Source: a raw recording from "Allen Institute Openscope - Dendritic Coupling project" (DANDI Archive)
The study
Awake head-fixed mice, free to run on a wheel, watch Gabor-patch sequences and natural movies whose patterns are violated in later sessions. Two depths of a visual cortical area are imaged together to ask whether coupling between apical dendrites and cell bodies depends on how well visual input matches predictions.

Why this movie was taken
It is one of many recordings, not chosen for what it shows, and may be uneventful. Male mouse 690226 (Cux2-CreERT2;Camk2a-tTA;Ai93, 164 days), anteromedial visual area. GCaMP6f in layer 2/3 pyramidal neurons brightens as calcium rises with activity. Left panel: nominal 48 µm, aimed at apical dendrites (may include upper somata). Right: nominal 167 µm, aimed at cell bodies. A bright cell can ghost at the same spot in the other panel. Gabor sequences ('rotate' block; four 0.3 s images, 0.3 s blank, every 1.5 s) run throughout; surprise sequences 7.8 to 10.5 s and 27.3 to 33.0 s. Recorded running speed is 0 throughout. Clip 0 to 50.11 s, 160 frames, about 0.31 s each (9.5 Hz, 3 averaged), so single 0.3 s images are barely resolved. Motion-corrected and denoised by the authors; contrast fixed separately per panel, gamma 0.7. Scale not recorded.

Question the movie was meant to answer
Which structures in each plane change brightness, when, and does this relate to regular or surprise sequences or to the other plane?

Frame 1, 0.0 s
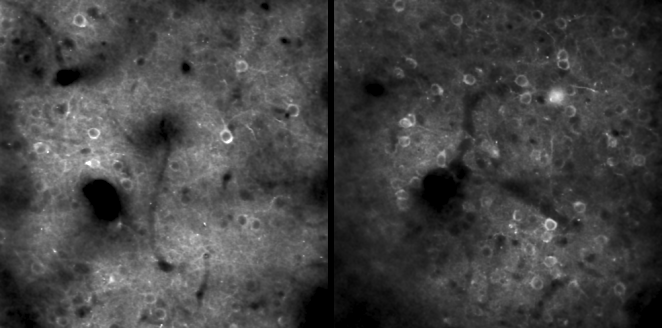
Layer 2/3 pyramidal neurons of the anteromedial visual area are seen here in two slices of one cortical column. Each cell body sends an apical dendrite toward the pia, where in other cortical work feedback and modulatory inputs arrive, while its basal dendrites collect mostly local and feedforward input. Spikes open voltage-gated calcium channels, and GCaMP6f brightens within tens to hundreds of milliseconds, then decays over several hundred. The experiment asks whether surprise sequences change how strongly dendrites and somata are active together.

In the deeper plane many somata appear as rings, because the indicator fills cytoplasm but is largely excluded from the nucleus. The shallow plane is mostly a fine haze of unresolved dendrites and axons, yet it also holds ringed somata, so it reaches upper layer 2 and is not purely dendritic. Blood vessels lack indicator and look dark; a large one lies at nearly the same place in both planes, probably a vessel diving through the cortex or its shadow.

A few somata outshine their neighbours, and one deep body glows throughout, perhaps from heavy expression, poor health or activity. One frame cannot separate expression from calcium, so this is a baseline; the mouse is stationary, and regular sequences are running.

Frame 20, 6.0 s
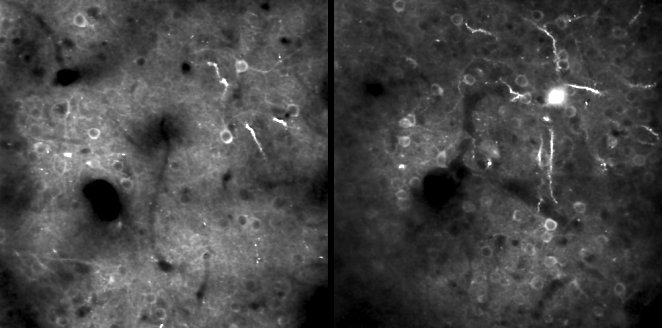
The deep, bright neuron fires two strong bouts, near 2.8 s and 6.0 s, and each time calcium rises across its arbor. Its radiating dendrites fill within one or two frames and are almost back to baseline by 4.1 s, while its soma is still well above its starting level when the second bout begins. The second bout lights more and longer branches, probably because of a larger burst. The soma was already fading slowly before the first bout, so part of its early glow is probably decay from an earlier burst.

Several shallow dendritic segments, scattered around the position above this soma, rise and fall with the deep branches. They do not trace those branches, so they are unlikely to be ghosts and are probably its apical tuft. Backpropagating spikes could fill the tuft, or dendritic spikes could help drive the burst; 0.3 s frames cannot show which leads. Far from this cell, a short shallow segment and a small deep process almost beneath it also brighten together by 6.0 s, perhaps one dendrite crossing both planes.

A shallow arbor at the field edge follows a different schedule, strongest at 4.4 and 5.0 s, and one deep soma flashes at 4.7 s. Sparse, cell-specific firing during regular sequences precedes any surprise.

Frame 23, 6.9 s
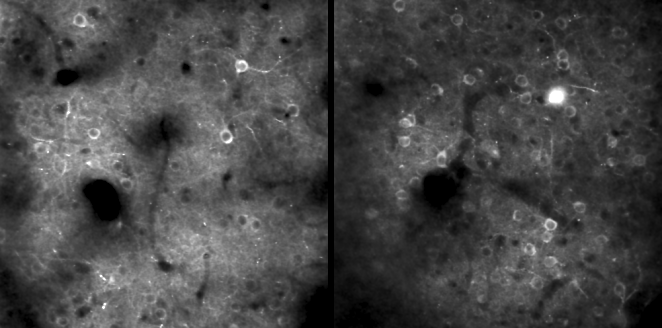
The large neuron's burst has ended, and calcium is being cleared from its arbor. Its deep branches and the shallow segments assigned to its tuft dim together from 6.3 s, with the steepest drop by 6.6 s. That pace fits GCaMP6f decay, with pumps and exchangers removing calcium and little new spiking. The shared fall supports their belonging to one cell, though two cells driven together could look the same. Faint distal branches vanish first while one strong proximal dendrite lingers, probably because it started brighter and because a thicker process clears calcium more slowly. The soma is saturated, so its own decay cannot be read.

Other cells become active as this one quiets. A shallow soma and its attached dendrite brighten together by 6.6 to 6.9 s, showing that some shallow dendritic signal belongs to upper layer 2 cells rather than to deeper somata. In the deep plane, a soma beside the large vessel brightens and another flashes at 6.6 s. All this still precedes the first surprise.

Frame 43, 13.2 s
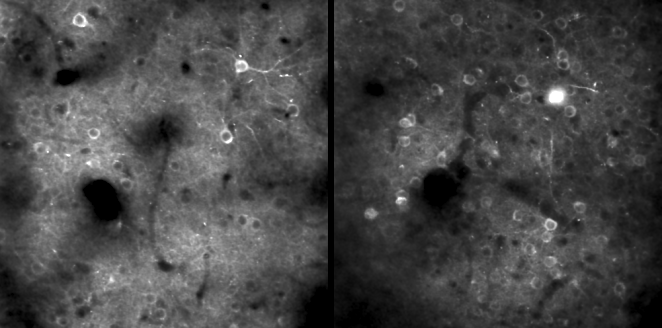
The large deep neuron stays quiet through the surprise sequences, then bursts again after regular sequences resume. Its soma dims steadily from 6.9 to about 10 s, which argues against a large burst in that time. From 12.0 s calcium floods its branches, and by 12.3 s the shallow segments assigned to its tuft as well; by 13.2 s both have mostly faded. This third joint event strengthens the tuft assignment, and so far its bursts do not follow the surprise. The soma takes seconds to dim while dendrites clear in about one, as expected from their larger surface-to-volume ratio. It shows no dark nucleus, perhaps because indicator fills it or the soma sits out of focus.

A second deep neuron, at the field edge, fires at 7.2 s and fills its long dendrites while shallow segments roughly above it light in the same frame, possibly another soma-tuft pair. The soma beside the vessel peaks at 7.6 s, and a nearby deep cell brightens weakly with it. Both events precede the first surprise sequence.

Within the surprise block one deep soma flashes at 8.2 to 8.5 s and a small shallow cell at 10.1 s, but that shallow cell fires more strongly at 11.3 s, after the block. The large neuron's neighbour flashes at 11.0 s, and at 13.2 s two deep somata and a shallow layer 2 cell with its dendrites are active.

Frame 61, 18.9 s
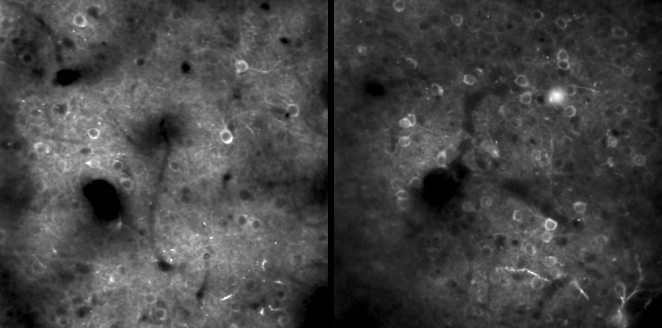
The large deep neuron bursts again during regular sequences, its fourth clear bout, with no surprise nearby. At 16.1 to 16.4 s calcium fills its branches and the shallow segments assigned to its tuft. The ringed layer 2 cell beside those segments had fired just before: calcium in its soma and dendrites builds from 15.1 s and peaks at 15.8 s, when the deep branches and most of those segments are still near baseline. The segments therefore follow the deep neuron rather than the layer 2 cell, which supports the tuft assignment. Shared input or chance could explain why the two cells fired so close together.

Both arbors are nearly dark by 17.0 s. The layer 2 soma clears by about 17.3 s, whereas the deep soma stays bright until about 18 s. The earlier surface-to-volume explanation is therefore not enough; stronger buffering by indicator or continued spiking may prolong its signal.

At 14.2 s the far-off shallow arbor that flashed at 4.4 s lights again, with no visible deep partner, so its soma may lie outside the imaged planes. At 18.9 s the deep neuron at the field edge fires again. As at 7.2 s, its long dendrites and the shallow segments roughly above it light together, so this repeats as a probable second soma-tuft pair.

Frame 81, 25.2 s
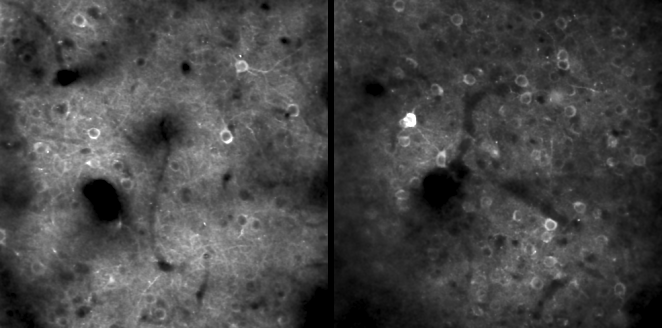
A local group of deep neurons fires in quick succession during regular sequences, before the second surprise. The soma beside the large vessel brightens first, by 23.6 s; a neighbour joined to it by a lit process starts at 24.0 s and is saturated by 24.3 s, when at least two nearby cells brighten too. Shared input or local connections could recruit them in this order, but one event cannot exclude chance, and the joining process, probably a dendrite, does not prove a synapse. The vessel-side cell is nearly back to baseline by 25.2 s while its neighbour stays saturated, partly because it started later and perhaps because it fired longer or clears calcium more slowly.

No matching shallow flare appears above them, so strong somatic calcium need not coincide with a visible tuft signal; their tufts may be thin, weakly invaded or outside the plane.

The shallow layer acts separately too. The far-off arbor seen at 4.4 and 14.2 s flashes at 19.9 s, its strongest event so far, without a visible deep partner. The layer 2 cell and its dendrites flare from 21.7 to 22.7 s while the large neuron's tuft segments stay dark, again separating the two arbors. Meanwhile the large deep soma fades over several seconds.

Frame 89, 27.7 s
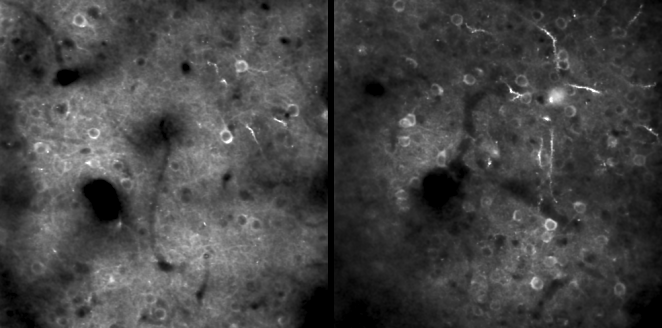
The large deep neuron bursts for a fifth time, about 0.4 s after the second surprise block begins. Its branches are near baseline at 27.4 s and strongly lit at 27.7 s, while its soma is only partly brightened; the soma's larger volume, stronger buffering or blurred focus may explain that lag, so it need not mean the dendrites fired first.

Several shallow segments light in the same frame with no flare in the nearby layer 2 somata, which supports their assignment to this neuron's tuft.

A surprise response is possible but unproven: four earlier bouts came during regular sequences and the first block evoked none. In a related design the unexpected image replaces the fourth of the sequence [PMC10192216], which would put this burst before it.

Other cells take turns. The earlier group's saturated member has mostly cleared by 26.2 s as a layer 2 cell and its dendrite flare, after a shallow soma at the field edge flashes at 25.5 s. Then one deep soma flashes at 26.5 s and another from 27.1 s. The last coincides with scattered shallow dendrites far from the position above it, so no clear tuft partner appears.

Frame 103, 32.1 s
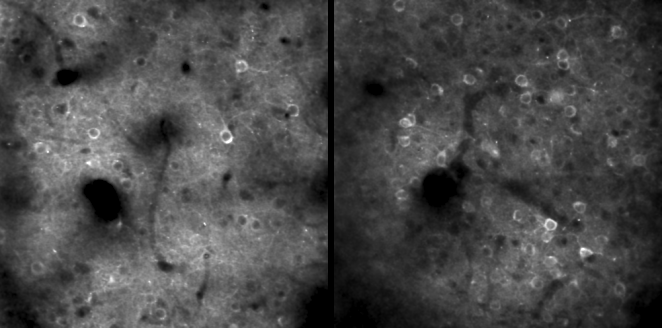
The large deep neuron bursts only once in this surprise block, then clears its calcium without a visible repeat. Soma, branches and the shallow segments assigned to its tuft all peak near 28.0 s and then part: branches and segments lose half their signal within about 0.3 to 0.6 s and are nearly dark by 29.3 s, while the soma takes about 1.6 s and dims steadily through 32.1 s. Slower somatic than dendritic calcium kinetics are also reported in layer 5 neurons [PMC6974354]; a large or heavily buffered soma would give such a tail. The uninterrupted dimming argues against another large burst as surprise sequences continue, so a consistent surprise response looks less likely.

The vessel-side neuron flashes at 30.6 s and has recovered by 31.5 s, without the companions that were active with it at 24.3 s. Those cells therefore do not always fire together, and their earlier overlap may reflect transient shared input or chance. At 32.1 s a different deep neuron brightens with its proximal dendrites. Neither flash has a clear shallow partner. In the shallow plane two layer 2 somata flash separately, at 29.6 and 30.9 s, so activity remains sparse and cell-specific.

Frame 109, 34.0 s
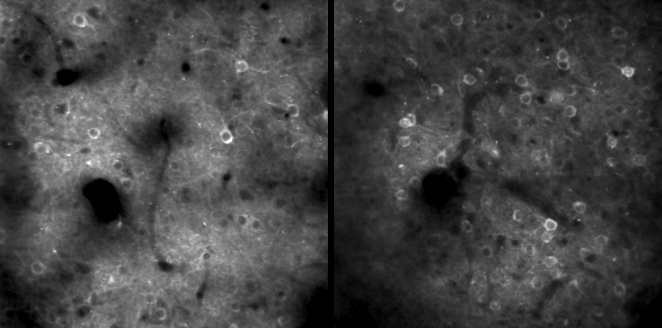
Two touching deep neurons fire almost together just as the second surprise block ends, while the large deep neuron stays quiet. Both somata are near baseline at 32.8 s. One is strongly filled with calcium from 33.1 to 33.4 s; the other peaks a frame later, at 33.4 s, and is still bright at 33.7 s when the first has mostly recovered, so light spreading between them cannot explain the whole event. Shared input is plausible, and the second cell had fired without the first near 9 s, so the pair is not locked. A process running from them toward the large vessel lights too, as expected if spikes invade a dendrite. The burst falls within a frame of the return to regular sequences, and a single coincidence cannot show a response to it.

At 33.1 s a shallow arbor also flares and fades within about 0.6 s. It lies far from the position above the pair, so it is probably not their tuft, and its own soma may be unimaged.

The deep neuron active at 32.1 s clears, soma and dendrites together, by 33.4 s. A deep soma near the field edge then brightens through 34.0 s, and another flashes briefly, so firing passes among sparse cells after the surprise, as before it.

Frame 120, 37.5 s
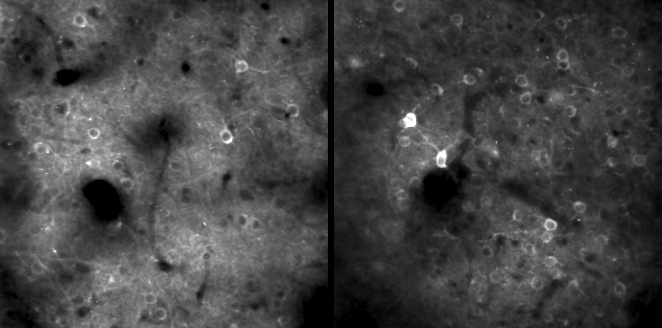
The vessel-side neuron and one of the touching deep neurons fire together during regular sequences, about 4.5 s after the surprise block ended. The touching cell starts first, at 36.9 s, and the vessel-side cell follows at 37.2 s; by 37.5 s both are filled with calcium, along with the process between them. The same two cells were active at 24.3 s, but then the vessel-side cell led. Repeated pairing hints at recurrent shared input or a local connection rather than chance, while the reversed order argues against one cell simply driving the other. The other touching cell had brightened briefly at 36.2 s. No matching shallow flare appears above them, again showing strong somatic calcium without a visible tuft signal.

The shallow plane shows the reverse: the far-off branched arbor, last bright at 19.9 s, lights again from 35.3 s, peaks across many branches at 35.6 to 35.9 s and is mostly dark by 36.9 s. Such a coordinated rise suggests backpropagating spikes or a dendritic spike in one cell. No deep soma flares with it; an earlier recording of the same site shows a similar arbor active with a layer 2 soma that would lie just outside this field.

At 34.4 s the short shallow segment and small deep process that brightened together at 6.0 s do so again.

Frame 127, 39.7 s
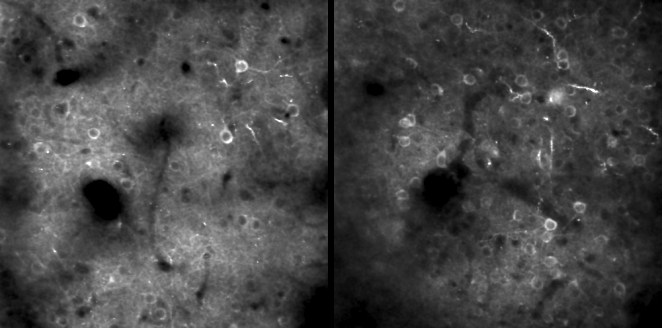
The large deep neuron begins a sixth bout at 39.7 s, during regular sequences and well after the surprise block. Within one frame calcium fills its long branches while its soma is only partly brightened, as at 27.7 s. Scattered shallow segments above it light in that same frame, again favouring a shared soma-tuft event. A nearby layer 2 soma brightens slightly, however, and short segments beyond its dendrite had glowed since 38.1 s and peaked at 38.8 s, before this bout, so not every shallow segment need be tuft.

Another deep neuron shows the same kind of pairing. Shallow branches and long deep dendrites both start to brighten at 38.1 s and peak at 38.4 s, when the lit shallow group sits above a blurred deep soma that also brightens. The deep dendrites are nearly dark by 39.1 s while the soma still glows faintly. This resembles the pairing seen at 7.2 and 18.9 s in the deep neuron at the field edge, but as both planes rise in the same frames, neither tuft nor soma can be said to lead.

The vessel-side neuron and its partner have largely cleared by 38.4 s.

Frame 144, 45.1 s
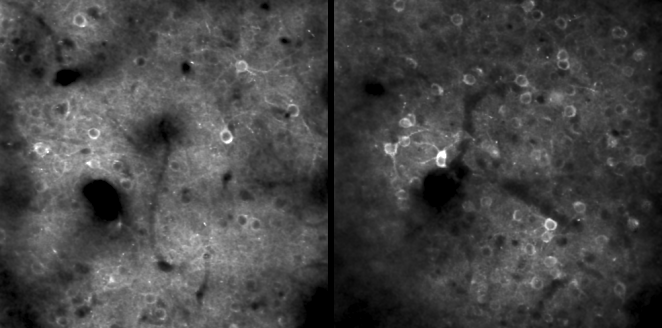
The layer 2 cell near the large neuron's tuft fires strongly on its own, keeping the two arbors apart. From 42.9 to 43.2 s calcium fills its soma and attached dendrites, but the scattered shallow segments that lit at 39.7 s stay dark, as do the large deep neuron's branches. Those segments therefore probably do not belong to this layer 2 cell. Its signal falls sharply by 44.1 s and is near baseline by 45.1 s. The large neuron's sixth bout had already ended: its branches were mostly dark by 40.7 s, before its soma had finished dimming.

From 44.4 s the vessel-side neuron fires again, and by 45.1 s calcium fills its branching dendrites. This time an outlying cell lights with it, peaking at 45.1 s along with a long process, while the touching pair remains near baseline. The vessel-side cell's partners thus change, which favours shifting shared input over one fixed connection. No comparably strong arbor lights above them. These flares occur during regular sequences, long after the surprise block.

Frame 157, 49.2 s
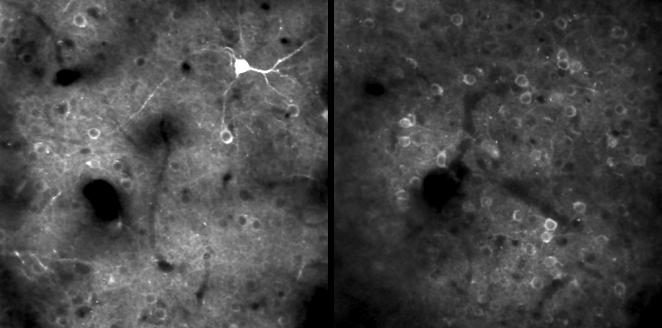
A layer 2 neuron fires a strong burst, flooding its soma and dendritic arbor with calcium by 49.2 s. Its ring was weak at 48.5 s and already bright at 48.8 s, so the rise took at most about 0.6 s. Near-simultaneous filling of many branches suggests backpropagating spikes, possibly with dendritic spikes. One branch reaches another ringed layer 2 soma that barely changes, so proximity does not ensure joint firing. A faint patch at the matching deep position is probably this cell's ghost.

The far-off shallow arbor that flashed at 19.9 and 35.6 s also lights at 49.2 s, without a comparably strong deep soma. It usually fires without the layer 2 neuron, so shared input or chance could explain this overlap.

After the 45.1 s event, the outlying cell is dim by 45.7 s, while the vessel-side soma stays bright until about 46.3 s. Its dendrites fade first, suggesting slower somatic clearance or continued spiking. At 46.0 s the short shallow segment and the small deep process almost beneath it, active together at 34.4 s, brighten together again. Another deep soma flashes at 48.5 to 48.8 s. The layer 2 burst comes about 16 s after the last surprise block, so such strong events need no surprise.

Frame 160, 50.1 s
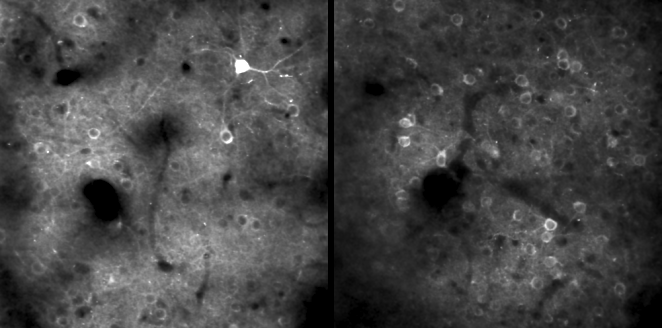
The layer 2 neuron's burst is ending, and calcium is leaving its branches while its soma stays saturated. Its thin outer dendrites dim from 49.5 to 50.1 s, before the thick proximal trunk, much as in the large deep neuron, probably because thin processes clear calcium faster. The far-off arbor that lit with it is already dark by 49.5 s, so its briefer signal fits a separate neuron.

As this arbor fades, short shallow segments beside it flare at 49.8 s and persist. The same segments lit as a group before and during the bout at 39.7 s, and at 38.8 and 47.0 s without a strong burst in either the large deep neuron or this layer 2 cell, so they probably belong to another neuron, although local dendritic calcium cannot be excluded. A small deep process roughly beneath them brightens in the same frame, but it also lit at 41.9 s without them, so a link between the two is uncertain.

Two deep somata, one of them in the touching pair, flash at 49.5 s without a clear shallow partner. The clip ends as it began, with sparse, shifting firing during regular sequences; only some cells show paired activity across planes, and no consistent surprise response is visible.

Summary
Layer 2/3 pyramidal neurons turn spikes into calcium entry, which can spread into their dendrites; GCaMP6f reports it with about one second's smoothing. Both planes contain somata, so the shallow plane is not purely dendritic.

Activity was sparse and cell-specific. One large deep neuron had six bouts, near 2.8, 6.0, 12.3, 16.1, 27.7 and 39.7 s. Its branches filled within a frame or two and lost half their signal in 0.3 to 0.6 s, while its soma usually dimmed for longer. Scattered shallow segments above it, probably its tuft, lit in all six. A second deep neuron, at the field edge, lit with shallow segments above it at 7.2 and 18.9 s, and a third did so once, at 38.4 s. A layer 2 cell fired with its attached dendrites, notably near 15.8, 22.7, 43.2 and 49.2 s. Deep neurons beside the large vessel fired in changing combinations at 24.3, 33.1, 37.5 and 45.1 s. One shallow arbor lit repeatedly without a deep partner, at 4.4, 14.2, 19.9, 35.6 and 49.2 s; an earlier recording of the same site suggests its parent is a layer 2 soma just outside the field. The mouse remained still throughout.

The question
The movie answers this partly. It clearly shows which structures brighten. The 39.7 s frame best shows probable cross-plane pairing: deep branches and scattered shallow segments light together, and over the clip their signals correlate at 0.93 to 0.95. The 15.8 and 43.2 s layer 2 bursts support that pairing, because most or all of those segments stay near baseline. Recorded 15 days earlier, the same neuron and segments also lit together, twice, on a blank screen, so the pairing is stable and such bursts need no Gabor sequence. The 32.1 s frame shows a deep cell active without a clear shallow partner. In layer 5 of primary visual cortex, about 40% of somatic transients likewise fade before the tuft, whereas tuft events almost always accompany somatic ones [PMC6974354].

No consistent surprise response is visible. The large neuron was quiet in the first block and burst once in the second, at 27.7 s. One bout in six is about what chance predicts, since surprise blocks fill about 17% of the clip. Across structures, new events were somewhat rarer in surprise blocks in the shallow plane (about 1.7 against 2.5 per second) and similar in the deep plane (2.0 against 2.2). Chance could produce both differences, and a recording from the posteromedial area of this mouse went the other way. Event onsets showed no reliable locking to the 1.5 s sequence. Two blocks cannot test whether coupling changes, and 0.3 s frames cannot show whether tuft or soma leads.

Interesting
1. Short shallow segments beside the layer 2 cell flare as a group many times, including 38.8, 40.0, 47.0 and 49.8 s. They follow neither the large neuron nor, consistently, the layer 2 cell. They are probably another neuron's dendrites, though local dendritic calcium is possible. Confidence is moderate. Tracing the arbors in a z-stack and imaging faster would decide.

2. The large neuron's soma shows no dark nucleus and, after strong bouts, takes about 1.6 s or more to lose half its signal. After the weakest bout, at 39.7 s, it takes about 0.6 s, like its dendrites, so the tail grows with bout size; clipping of the brightest signal exaggerates this. Indicator in the nucleus, which goes with abnormal calcium responses elsewhere [PMC9699699], strong buffering, defocus or continued spiking could contribute. The cause is uncertain. Simultaneous electrical recording and a focal series would help.

3. The vessel-side neuron fires without strong partners at 30.6 s, with the same neighbour at 24.3 and 37.5 s, and with a different cell at 45.1 s. It led that neighbour the first time and followed it the second. This could mean shifting shared inputs. Confidence is low to moderate. Long recordings tested against shuffled event times, then paired recordings or single-cell stimulation, would test chance and direct connections.

